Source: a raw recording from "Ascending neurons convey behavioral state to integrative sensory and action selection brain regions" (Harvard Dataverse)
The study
Ascending neurons run from the fly's ventral nerve cord to the brain. The authors image their axons by two-photon microscopy in cross-section in the neck connective while a tethered adult female Drosophila behaves on a ball, spontaneously or after CO2 puffs.

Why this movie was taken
It is one of 50 lines shown from a screen; different lines label different neurons and are not controls for each other. SS41806 split-Gal4 drives OpGCaMP6f (cyan, calcium) and tdTomato (red, activity-independent); both bright looks whitish. Top: side camera, fly facing right. Bottom: axon cross-section, about 0.13 µm/pixel horizontally; other scales unknown. White outlines and magenta numbers 0-3 are burned-in ROI marks and can hide axon. Video is 30 frames/s, 0-9.97 s; the two-photon image updates only about 4.3 times/s. CO2 puffs from in front at 3.9-4.9, 6.3-7.1 and 9.4-10.0 s (±0.2 s); another ended about 1.3 s before the start. The rendering is noisy and compressed, not dF/F, so small changes may be invisible; black margins are inferred padding or motion correction. The window was picked automatically from fluorescence traces.

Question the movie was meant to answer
Does the calcium signal in these axons vary with what the fly is doing or with the puffs, and if so, how?

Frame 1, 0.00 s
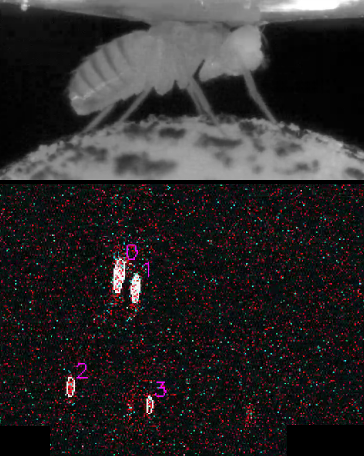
Ascending neurons have their cell bodies and input dendrites in the ventral nerve cord, the fly's counterpart of a spinal cord, and send axons through the neck to the brain. Known members of this class report self-motion, posture or actions such as walking and grooming, which helps the brain separate self-generated from external sensory input. Here the neck connective is cut optically in cross-section, so each outlined spot is one axon or a tight bundle. When these neurons spike, calcium enters through voltage-gated channels and OpGCaMP6f brightens, then fades over a few hundred milliseconds or longer as calcium is cleared; tdTomato stays as the reference for axon position and movement. Spontaneous behaviour and frontal CO2 puffs will test whether the signal follows the fly's actions, the stimulus, or both.

At this moment the fly stands with its visible legs on the ball and its abdomen extended, although one frame cannot separate a pause from a step. Axons 0 and 1 carry GCaMP signal alongside tdTomato, filling their outlines whitish, whereas 2 and 3 show mainly tdTomato. The first pair may therefore hold raised calcium, perhaps left from the puff that ended 1.3 s earlier, or simply express more indicator; only change over time can tell.

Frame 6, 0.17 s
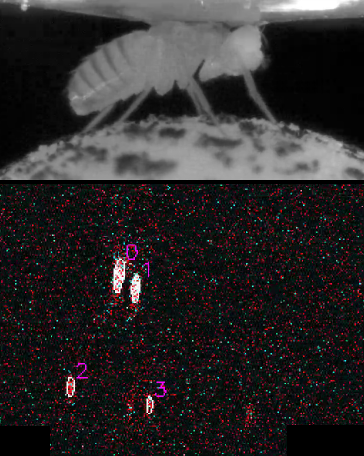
The fly is standing still: over these 0.17 s its feet keep their places and the ball's pattern does not turn beneath them, so the earlier doubt between a pause and a step resolves toward a pause. Standing is still an active state, because leg motor neurons must hold muscle tone against the ball and leg proprioceptors probably keep reporting load and joint angle to the nerve cord, but no movement is visible here that could drive a walking- or grooming-related burst.

The axons cannot yet be judged for change, since the two-photon image has not refreshed and even its background noise is identical. The strong GCaMP signal in axons 0 and 1 is therefore the same single measurement, now paired with a quiet posture. It could be resting fluorescence, tonic firing during standing, or calcium still decaying from earlier activity.

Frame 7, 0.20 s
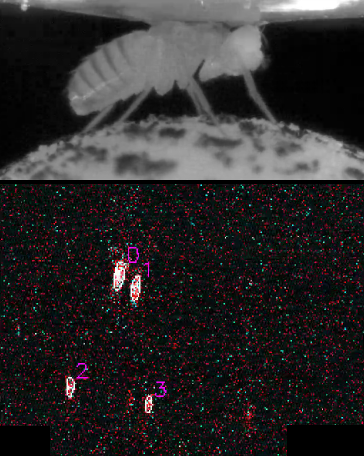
The fly keeps its standing posture, and the first fresh two-photon sample gives a second reading of the axons during this pause. Axon 1 now shows more tdTomato with less GCaMP overlying it, and axon 0 is still whitish but somewhat less completely filled. Axons 2 and 3 remain mostly tdTomato, with no clear change.

If real, the drop in axon 1 would fit calcium being pumped out after earlier firing, which would weaken the idea that its brightness was only higher indicator expression. The fall would then come from activity before the excerpt began, since no movement or puff occurs here to explain it. One noisy sample cannot establish that, however: the outlined profiles of both axons also became slightly smaller, so a small shift of the neck tissue through the imaging plane could alter the signal too. A continued decline while the fly stays still would support calcium clearance.

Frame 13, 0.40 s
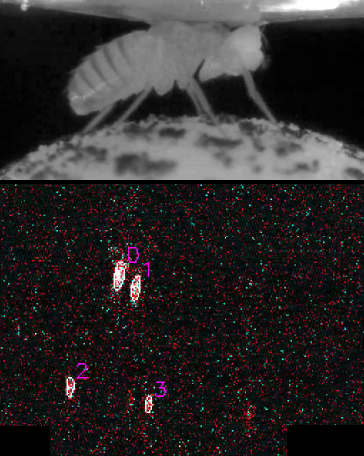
The fly goes on standing: none of its visible feet lifts or slips, the ball stays still beneath it, and the abdomen and head hold their posture. The pause has therefore lasted for all 0.4 s seen so far, with no puff, so neither stepping nor a fresh stimulus is available to drive these axons.

Their calcium cannot be followed over this interval, because the two-photon image is still the sample first shown at 0.20 s, down to its background speckle. The unchanged signal in axons 0 and 1 is thus not evidence that calcium has levelled off, and the possible fall in axon 1 still rests on a single comparison. Whether it reflects calcium clearance or a small tissue shift remains open.

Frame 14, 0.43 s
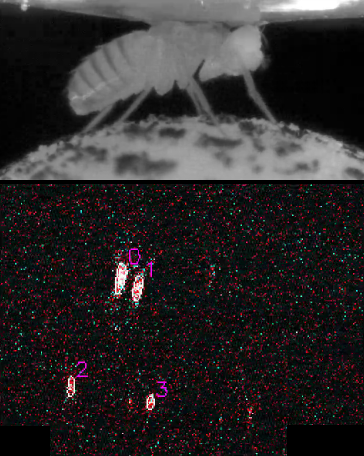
The fly holds its stance with no visible step, ball rotation or puff, while a new two-photon sample gives a third reading of the axons. Axon 0 keeps strong GCaMP signal over its tdTomato, and axon 1 still shows a patchy mixture of the two, about as before. Axons 2 and 3 remain mainly tdTomato. The decline expected if axon 1 were still clearing calcium has therefore not clearly continued. This weakens the clearance idea without excluding it, since calcium may already be near baseline and small changes are lost in the noise.

Axons 0 and 1 have moved sideways together, but only by about a quarter of a micrometre. The connective thus probably shifts a little even in a standing fly, perhaps through small muscle or gut movements not visible here. With no stimulus or movement to account for the earlier dip, tissue movement or noise explains it at least as well. The persistent signal in axon 0 fits tonic activity or higher resting indicator fluorescence.

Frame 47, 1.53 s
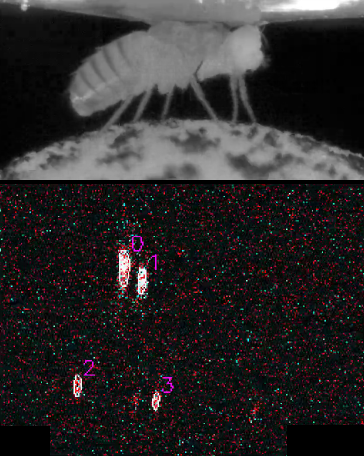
The fly ends its pause and begins walking forward. It holds its stance until about 1.0 s; by 1.17 s the ball's pattern is sliding backward beneath it, and at about 1.33 s a foreleg swings forward off the ball. At 1.53 s both visible forelegs are down and the legs have new footholds. Leg motor circuits in the nerve cord are probably now alternating swing and stance. With no puff for over 2 s, the bout is probably self-initiated, although a delayed effect of the earlier puff cannot be excluded.

The axons show no clear calcium response to this onset. Axon 1 has more GCaMP overlap than at 0.43 s, but comparable fluctuations occurred during standing; axon 0 stays strongly labelled and 2 and 3 mainly tdTomato. Axons 0 and 1 have also shifted relative to 2 and 3, so tissue deformation could contribute. Only a few samples cover the walking so far, leaving a slow or small rise possible.

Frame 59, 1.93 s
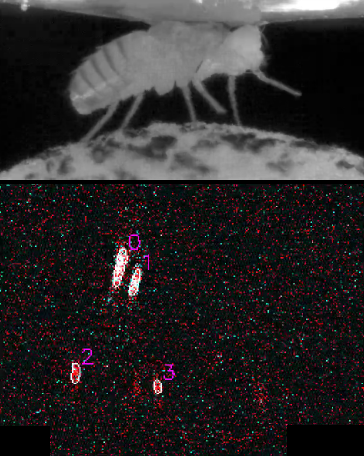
The fly sustains forward walking: the ball keeps sliding backward, surging to two or three times its usual pace near 1.8 s and again at 1.93 s, while the legs repeatedly lift and replant. A foreleg is in swing at 1.67 s, both are down at 1.73 s, and a foreleg reaches forward again at 1.87 to 1.93 s, with a hindleg also briefly lifted at 1.87 s. Nerve-cord leg circuits are therefore probably cycling through several steps, with no puff driving them, and propulsion comes in pulses.

Two fresh samples cover this phase. Axons 0 and 1 stay strongly GCaMP-positive and look fuller, whereas 2 and 3 remain mainly tdTomato. A modest walking-related calcium rise in 0 and 1 is possible. However, their profiles have also lengthened and tilted together, and 2 and 3 have moved toward them, so walking is probably deforming the neck connective and changing how much of each axon is sampled. Walking thus coincides with clear tissue movement, but a calcium response remains unproven, and axons 2 and 3 show no obvious one.

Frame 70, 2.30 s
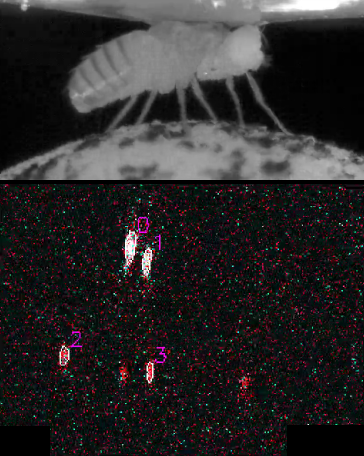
The fly keeps walking forward. The ball slides backward throughout, and the near legs go through further swings: a foreleg is held out at 2.00 and 2.13 s, and by 2.30 s all visible feet are on the ball, probably in a brief overlap of stance phases, since the ball is still turning. Nerve-cord leg circuits thus sustain the bout without a puff.

Two new samples show axons 0 and 1 still rich in GCaMP, but their profiles have shortened and lost some tilt. The fuller look at 1.93 s therefore probably owed much to tissue deformation. Pair 0 and 1 has moved a little over a micrometre sideways while 2 and 3 moved about as far the other way, and two unoutlined tdTomato profiles have become clearer at 2.30 s. Because tdTomato does not report activity, this points to the connective shearing and shifting through the imaging plane. GCaMP overlap in axon 0 remains dense, so elevated calcium during walking is possible; axons 2 and 3 still show no obvious rise.

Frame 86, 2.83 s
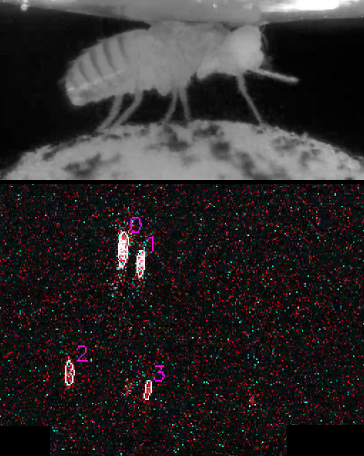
The fly interrupts its forward walk with a short pivot, then walks on, all without a puff. From 2.40 to 2.53 s the near flank of the ball slides toward the head with no forward roll, so the fly is turning toward its near side. At 2.50 to 2.53 s both forelegs are off the ball, reaching forward. Forward sliding is re-established by about 2.7 s, with a foreleg held out at 2.67 and 2.83 s and a middle leg lifted at 2.73 s. Freely walking flies make similar pivots, turning while slowing or reversing, by shortening strides on the inside of the turn (PMC12778575). Steering commands probably acted on the leg circuits here, and this turn was self-initiated.

Two new axon samples give no clear calcium change with the pivot. Axons 0 and 1 remain GCaMP-rich, though by 2.83 s more tdTomato shows through axon 0's upper end. The connective is still moving: 0 and 1 have shifted nearly 1 µm, 2 and 3 now lie farther from them, and the unoutlined tdTomato profiles have faded, probably by leaving the focal plane. Axons 2 and 3 stay mainly tdTomato. At about 4.3 samples per second, any modulation by individual steps would be missed.

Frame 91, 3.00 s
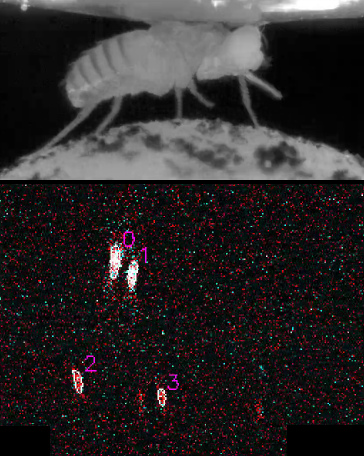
The fly keeps walking forward unprompted, and its leg circuits complete another round of steps. The foreleg held out at 2.83 s lands by 2.87 s, both forelegs bear on the ball at 2.93 s, and a foreleg swings forward again at 2.97 to 3.00 s, when a middle leg is also lifted and a hindleg stretches far back. The ball slides backward but nearly stalls between 2.93 and 2.97 s, so propulsion probably comes in pulses as legs exchange support.

The single new axon sample shows GCaMP overlap restored at axon 0's upper end and denser in axon 1, so the possible dip at 2.83 s did not last. A calcium rise could explain this, but 0 and 1 shifted about 1 µm while 2 and 3 moved about 1.4 µm the opposite way, and the unoutlined tdTomato profiles strengthened again. That resembles the shear at 2.30 s, so recurrent movement of the connective remains at least as likely. Axons 2 and 3 still show mainly tdTomato.

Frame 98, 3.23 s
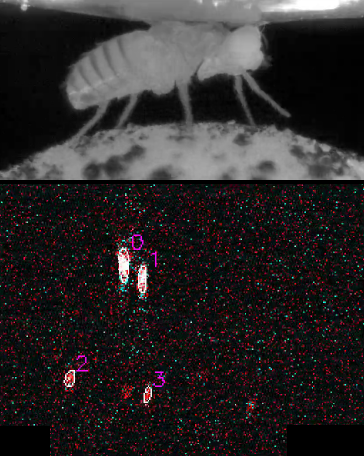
The fly picks up its forward walk again and turns as it does so, without a puff. The ball creeps backward until about 3.07 s, then its near flank slides several times faster from 3.10 to 3.23 s. Most of that extra speed is rotation about the vertical axis, carrying the fly toward its far side, while the forward roll merely regains the pace of earlier walking. A leg change comes with it: the hindleg stretched far back is replanted closer to the body by 3.13 s, a foreleg and a middle leg are lifted at 3.17 s, and both forelegs are down at 3.20 s. Turning while still moving forward fits the swerve described in freely walking flies, in which strides on the outside of the turn lengthen (PMC12778575).

One new axon sample accompanies this, and it shows no clear calcium rise. Axon 0 keeps a dense GCaMP core and axon 1 looks no brighter. Axons 2 and 3 stay mainly tdTomato; they have moved about 1.4 µm opposite to 0 and 1 and changed tilt, so the connective is still deforming. A delayed or weak turning-related signal could still be missed.

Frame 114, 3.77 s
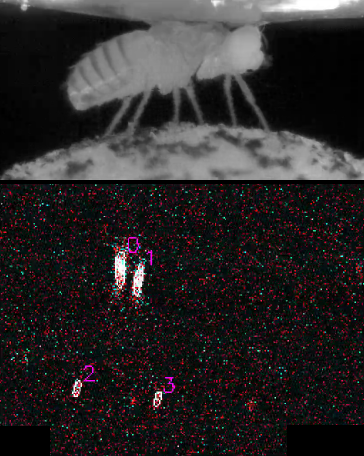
The fly keeps walking forward, with the ball sliding backward throughout, more slowly near 3.35 s and faster again by 3.6 s, and probably still turning slightly. A foreleg is held forward at 3.33, 3.50 and 3.67 s, each time with a middle leg lifted, and by 3.77 s all visible legs are back on or near the ball. Nerve-cord circuits are probably coordinating fore- and middle-leg swings at roughly six per second, as expected for the alternating tripod gait known in fast-walking flies, though the sides are hard to tell apart here.

Two new samples show axons 0 and 1 still rich in GCaMP. They are compact and tilted at 3.50 s, then longer and fuller at 3.77 s. Calcium may have risen with the faster walking, but tdTomato spreads around them too, and 2 and 3 shrink while shifting about 1.1 µm from their 3.23 s position, so connective movement remains a strong alternative. Axons 2 and 3 show no clear GCaMP rise. The next puff is due around now, so any response to it will start from a walking state.

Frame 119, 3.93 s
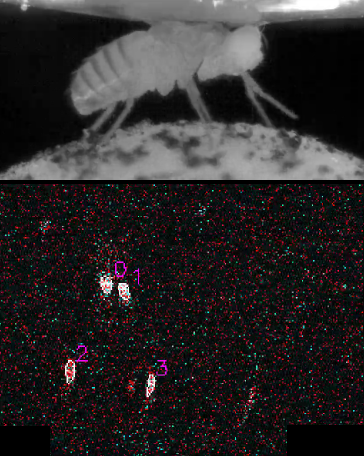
The fly brings its forward walk almost to a stop as the CO2 puff is due to begin. A foreleg swings forward at 3.80 to 3.83 s, first with a middle leg lifted, and lands by 3.87 s with the hindlegs stretched far back. The ball slides quickly until about then and has almost stopped by 3.93 s, when a foreleg swings again and the abdomen hangs slightly lower. Nerve-cord circuits may be reacting to CO2, but a similar brief stall occurred without a puff near 2.95 s, and puff onset is uncertain by 0.2 s.

The single new sample shows no calcium rise in 0 and 1. Both shrink sharply, so tdTomato falls along with GCaMP, and they shift nearly 2 µm sideways and toward 2 and 3, which lengthen. Axon 3 looks whiter inside, but it did so once during quiet standing at 0.43 s too. Faint unoutlined profiles also appear. This points to connective deformation, perhaps from the abdominal movement, rather than calcium clearance; the fuller look at 3.77 s probably also depended partly on tissue position.

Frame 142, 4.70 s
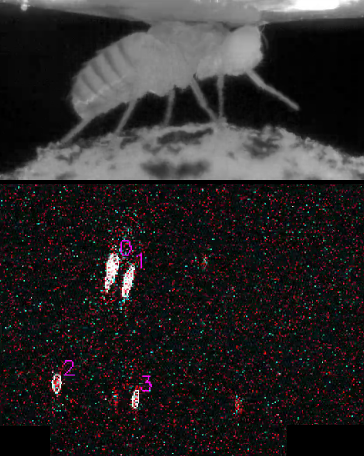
The fly backs up and pivots as the first CO2 puff comes on, so the stall at 3.93 s was the start of a reversal. From about 3.97 to 4.43 s the near flank of the ball sweeps toward the head, turning the ball by roughly a quarter turn about its vertical axis. Until about 4.2 s the ball also rolls backward as in reverse walking, so the fly retreats while rotating toward its near side. The forelegs and hindlegs are re-placed in quick succession, and from 4.47 s forward sliding returns and gathers pace by 4.70 s. Backward walking is rare and brief in spontaneously behaving tethered flies (PMC9605690), so a reaction to the puff is likely, though onset is uncertain by 0.2 s and a milder pivot came without a puff near 2.45 s. Moonwalker descending neurons are one candidate for the retreat command (PMC7710706).

Three new axon samples show 0 and 1 long, then compact at 4.43 s, then long again, without a clear GCaMP gain. Axons 2 and 3 look whiter inside: GCaMP fills about half of their profiles, against about a third during the earlier standing and walking, while their tdTomato is unchanged. A modest calcium rise during the puff and reversal is therefore possible, although single samples are noisy and the tissue moves by 1 to 2 µm.

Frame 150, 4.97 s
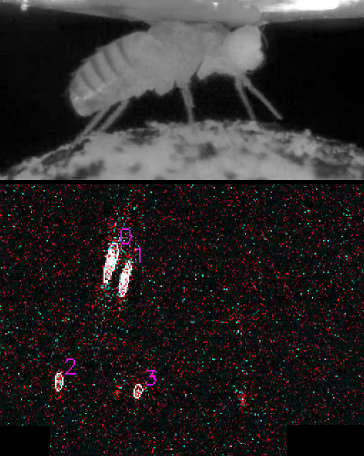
The fly has settled back into brisk forward walking as the CO2 puff is due to end, so the reversal did not last as long as the stimulus. The ball barely turns as the forward-held foreleg lands by 4.73 s, then slides backward quickly through 4.97 s. A foreleg swings again at 4.87 s with a middle leg lifted, both forelegs are down at 4.93 s, and a foreleg is lifting by 4.97 s. Stepping circuits have thus regained roughly the rhythm they had before the puff, with propulsion probably dipping as support passes between legs.

The one new sample shows axons 0 and 1 still densely filled with GCaMP over tdTomato, without a clear rise. Axon 3 shortens, and one unoutlined profile fades, continuing the pattern of connective deformation. Axons 2 and 3 remain somewhat richer in GCaMP than before the puff, about half filled, but nothing changes sharply near puff offset. If their signal did rise with the puff, it has outlasted the backward steps.

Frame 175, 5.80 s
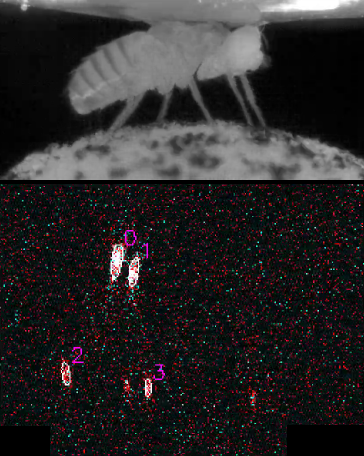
The fly halts its walk soon after the CO2 puff, then restarts it. A foreleg swings far forward at 5.10 s and is down by 5.24 s; from 5.10 to 5.40 s the ball barely turns, and the stance at 5.40 s matches 5.24 s. A foreleg then swings at 5.54 s, and by 5.67 and 5.80 s the ball has moved on with the legs re-placed. Stepping circuits probably gave way briefly to postural support. The pause begins within about 0.2 s of the puff's end, so a link to puff offset is possible, as is a spontaneous stop.

Axon 0 stays rich in GCaMP through the pause and the restart, with no change beyond the sample-to-sample noise, so its signal does not follow this stop. Axons 2 and 3 drift back only part of the way toward their earlier, mainly tdTomato appearance, and vary from sample to sample. They shift about 1.3 µm at restart, so tissue movement resumes too.

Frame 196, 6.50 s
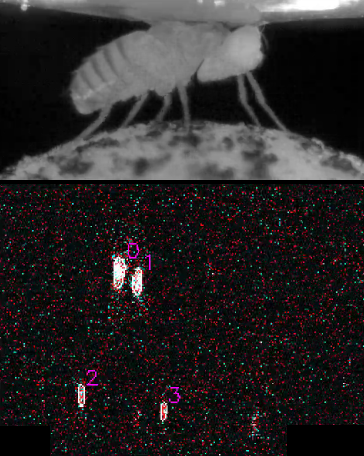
The fly reverses its walk around the time this second CO2 puff begins. It strides forward at first, turning toward its far side near 6.0 s, and slows to a standstill by about 6.3 s; between 6.33 and 6.50 s the ball rolls toward the head. One foreleg foot appears to travel forward with the ball, as a stance leg does in backward walking, while the raised foreleg comes down. In other flies, moonwalker descending neurons drive backward walking (PMC7710706); similar commands may be acting here, possibly as retreat from the frontal puff. The first puff brought a larger reversal with a pivot, so a repeated reaction to the stimulus becomes more plausible, although puff timing is uncertain by 0.2 s.

Three new axon samples show 0 and 1 still GCaMP-rich and by 6.50 s compact, without a clear rise. Axon 2 looks whiter, with GCaMP filling about six-tenths of its profile, while axon 3 is less changed. A calcium rise in 2 is possible, but 2 and 3 also shift nearly 3 µm and one unoutlined profile fades, so tissue movement may contribute.

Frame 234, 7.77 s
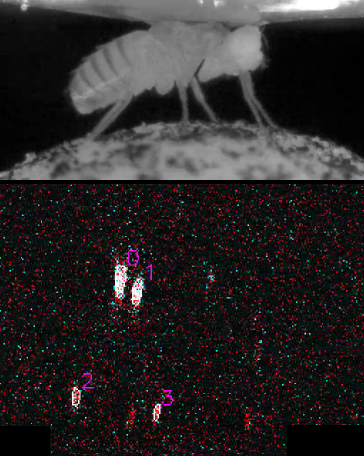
The fly follows its backward steps with a turn toward its far side and then stops while the second CO2 puff is ending. From about 6.60 to 6.83 s the near flank of the ball slides toward the abdomen without forward roll, some 35 to 40 degrees of turning. The legs are planted by about 6.94 s, apart from small adjustments near 7.1 s, and the ball is almost still from 7.34 s. Nerve-cord circuits thus probably switch from stepping to postural support. The first puff's end was also followed by a stop, which makes a link plausible, but two cases cannot exclude spontaneous stops.

Axons 2 and 3 are at their whitest at 6.73 to 6.97 s, with GCaMP filling about seven-tenths of each profile, then fall back by 7.20 s while their tdTomato is unchanged. Both axons rise and fall together near the end of the puff, which fits a real calcium transient better than shear, though it could follow the puff, the reversal or the turn. Axons 0 and 1 lengthen and tilt at 6.94 s, then shift less once the legs stop, supporting stepping as a source of connective movement. They stay dense with GCaMP through about 0.4 s of standing, fitting tonic activity, high resting fluorescence or calcium not yet cleared.

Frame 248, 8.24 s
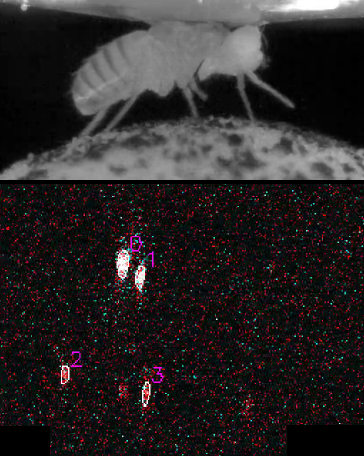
The fly holds its stance until about 7.94 s, then resumes walking without a puff. A foreleg swings forward at 8.00 s, the ball slides backward from then on, at first with more turning than forward progress, and by 8.17 to 8.24 s a hindleg has stretched far back and been re-placed and a middle leg is lifted. Its nerve-cord circuits have probably returned from postural support to stepping. Walking also restarted after the halt near the first puff's end, so these stops were only temporary.

Axons 0 and 1 stay dense with GCaMP through the last standing sample, over half a second after the ball nearly stopped, strengthening the case that their signal does not require ongoing stepping. In the first walking sample axon 0 is shorter but solidly filled; a small calcium rise is possible, but 2 and 3 shift about 1.3 µm sideways and 3 lengthens, so connective movement returns with stepping. A faint, unoutlined GCaMP-positive profile vanished before the legs moved, perhaps by leaving the focal plane. Axons 2 and 3 show no clear rise.

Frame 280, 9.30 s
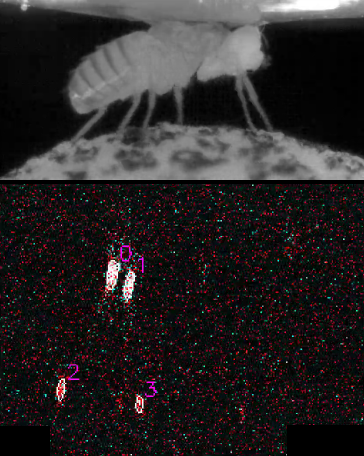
The fly sustains the forward walk it resumed near 8.0 s, with no puff, so its nerve-cord stepping circuits seem fully re-engaged. The ball's pattern keeps sliding toward the abdomen while the footholds change, until it slows at about 9.25 s. A foreleg is held forward in most views and reaches far ahead at 9.14 s, as a middle leg lands close behind the other foreleg; by 9.30 s both forelegs are down and the near flank of the ball has just begun to move toward the head.

Five new samples cover this walking, and none shows a clear sustained calcium rise in axons 0 and 1. They lengthen and tilt at 8.60 s, and by 9.30 s they have shifted about 1.5 µm sideways and toward 2 and 3, with GCaMP filling much as at 8.24 s. With strong signal during standing too, this fits tonic activity or high resting fluorescence better than a large walking response. Axons 2 and 3 are mainly tdTomato again, with GCaMP filling about a third of each profile, as in the earlier puff-free walking, so walking itself does not seem to raise their calcium.

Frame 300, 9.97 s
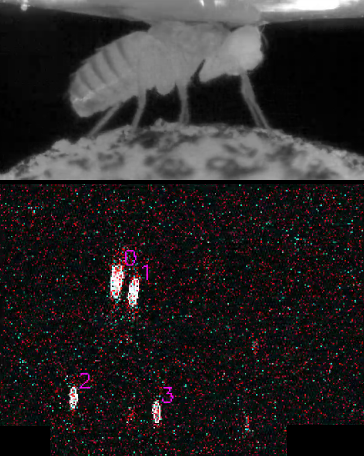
The fly breaks off its forward walk just as the third CO2 puff is due to start. Between 9.30 and 9.43 s the near flank of the ball swings about 20 degrees toward the head, with no backward roll, so this is a turn toward the near side; the fly then creeps backward only slightly until about 9.7 s while the legs are re-placed and a foreleg is held out at 9.64 s. By 9.87 to 9.97 s the marks drift back toward the abdomen. All three puff onsets have now brought an abrupt break in forward walking, with clear backward rolling at the first two. An avoidance response to frontal CO2 or its airflow is therefore likely, though the turn may begin just before this puff.

Two new samples show axons 0 and 1 GCaMP-rich, with no clear sustained rise. By 9.87 s axons 2 and 3 look whiter inside, with GCaMP filling about seven-tenths of each profile while tdTomato is unchanged. They shift nearly 2 µm and 3 lengthens, and their outlines hide much of them. However, a similar whitening came with the second puff and a weaker one with the first, and none came with the puff-free pivot near 2.45 s. Axons 2 and 3 thus probably carry a calcium signal tied to the puffs or the retreat they trigger; 0 and 1 show no consistent tie to either.

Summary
Ascending neurons carry information from the ventral nerve cord to the brain. OpGCaMP6f reports calcium, and so indirectly spiking, in their neck axons; tdTomato marks their position. The fly stands until about 1.0 s, then walks forward without a puff, with a short pivot at 2.40-2.53 s and turns while walking near 3.1 s. As the first CO2 puff comes on it backs up and pivots by about a quarter turn (3.97-4.43 s), walks forward again, pauses from about 5.1 to 5.4 s and restarts. It steps backward at 6.33-6.50 s, near the second puff's onset, turns, stands from about 6.9 to 7.9 s, walks forward again, and turns from 9.30 s near the third. Nerve-cord circuits thus switch between support, forward stepping, turning and retreat, probably under descending commands.

Axons 0 and 1 stay GCaMP-rich in all these states. Axons 2 and 3 are mainly tdTomato during puff-free standing and walking but become richer in GCaMP around the puffs. All the profiles shift and change shape, mostly during stepping.

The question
The movie answers in part. Axons 2 and 3 probably vary with the puffs or the reactions to them. GCaMP fills about a third of their profiles while the fly stands (0-1 s) or walks (1.1-3.7 and 8.1-9.3 s), about half around the first puff, and about six-tenths around the second and third, peaking at 6.73-6.97 and 9.74-9.97 s. It falls back by 7.20 s, and tdTomato stays level throughout. An unoutlined profile nearby shows the same tendency. The effect is modest, the samples are noisy and the puffs only three, so the evidence is moderate. Because every puff came with a reversal or turn, stimulus and action cannot be separated; the puff-free pivot near 2.45 s brought no rise, which slightly favours the puff or true backward walking over turning.

Axons 0 and 1 show no consistent tie to walking or puffs: they are strongly labelled while standing, walking and retreating. However, about half of their area is already at the top of the display range, so rises could be hidden. Tonic activity and high resting fluorescence remain indistinguishable.

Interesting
1. Forward walking breaks off within about 0.2 s of all three puff onsets, with backward rolling at two and turning toward the near side at the first and third. Frontal CO2 or its airflow may trigger retreat through descending neurons such as moonwalkers, which can drive backward walking in other flies (PMC7710706). Confidence is moderate: puff timing is uncertain, a pivot also came without a puff, and a fly of another line (SS29893) kept walking forward through its puff. Compare many CO2 and plain-air puffs with precise valve timing, then silence moonwalker neurons.

2. Axons 2 and 3 appear to brighten together around the puffs. They could relay retreat or turning to the brain, or respond to the puff itself. Confidence is moderate that they rise, low about why. Record them in flies that do not move during puffs, and during spontaneous backward walking.

3. Pair 0 and 1 moves largely independently of pair 2 and 3, by up to about 2 µm between samples, and both shift much less when the legs stop. Leg, neck or abdominal movement probably deforms the connective. Image tdTomato in volumes while tracking legs and abdomen.

4. Axons 0 and 1 carry much more GCaMP signal relative to tdTomato than 2 and 3. The pairs could be different neuron types, with 0 and 1 tonically active or simply expressing more indicator. Trace single cells with multicolour labelling, silence the neurons to measure resting fluorescence, and record them electrically.

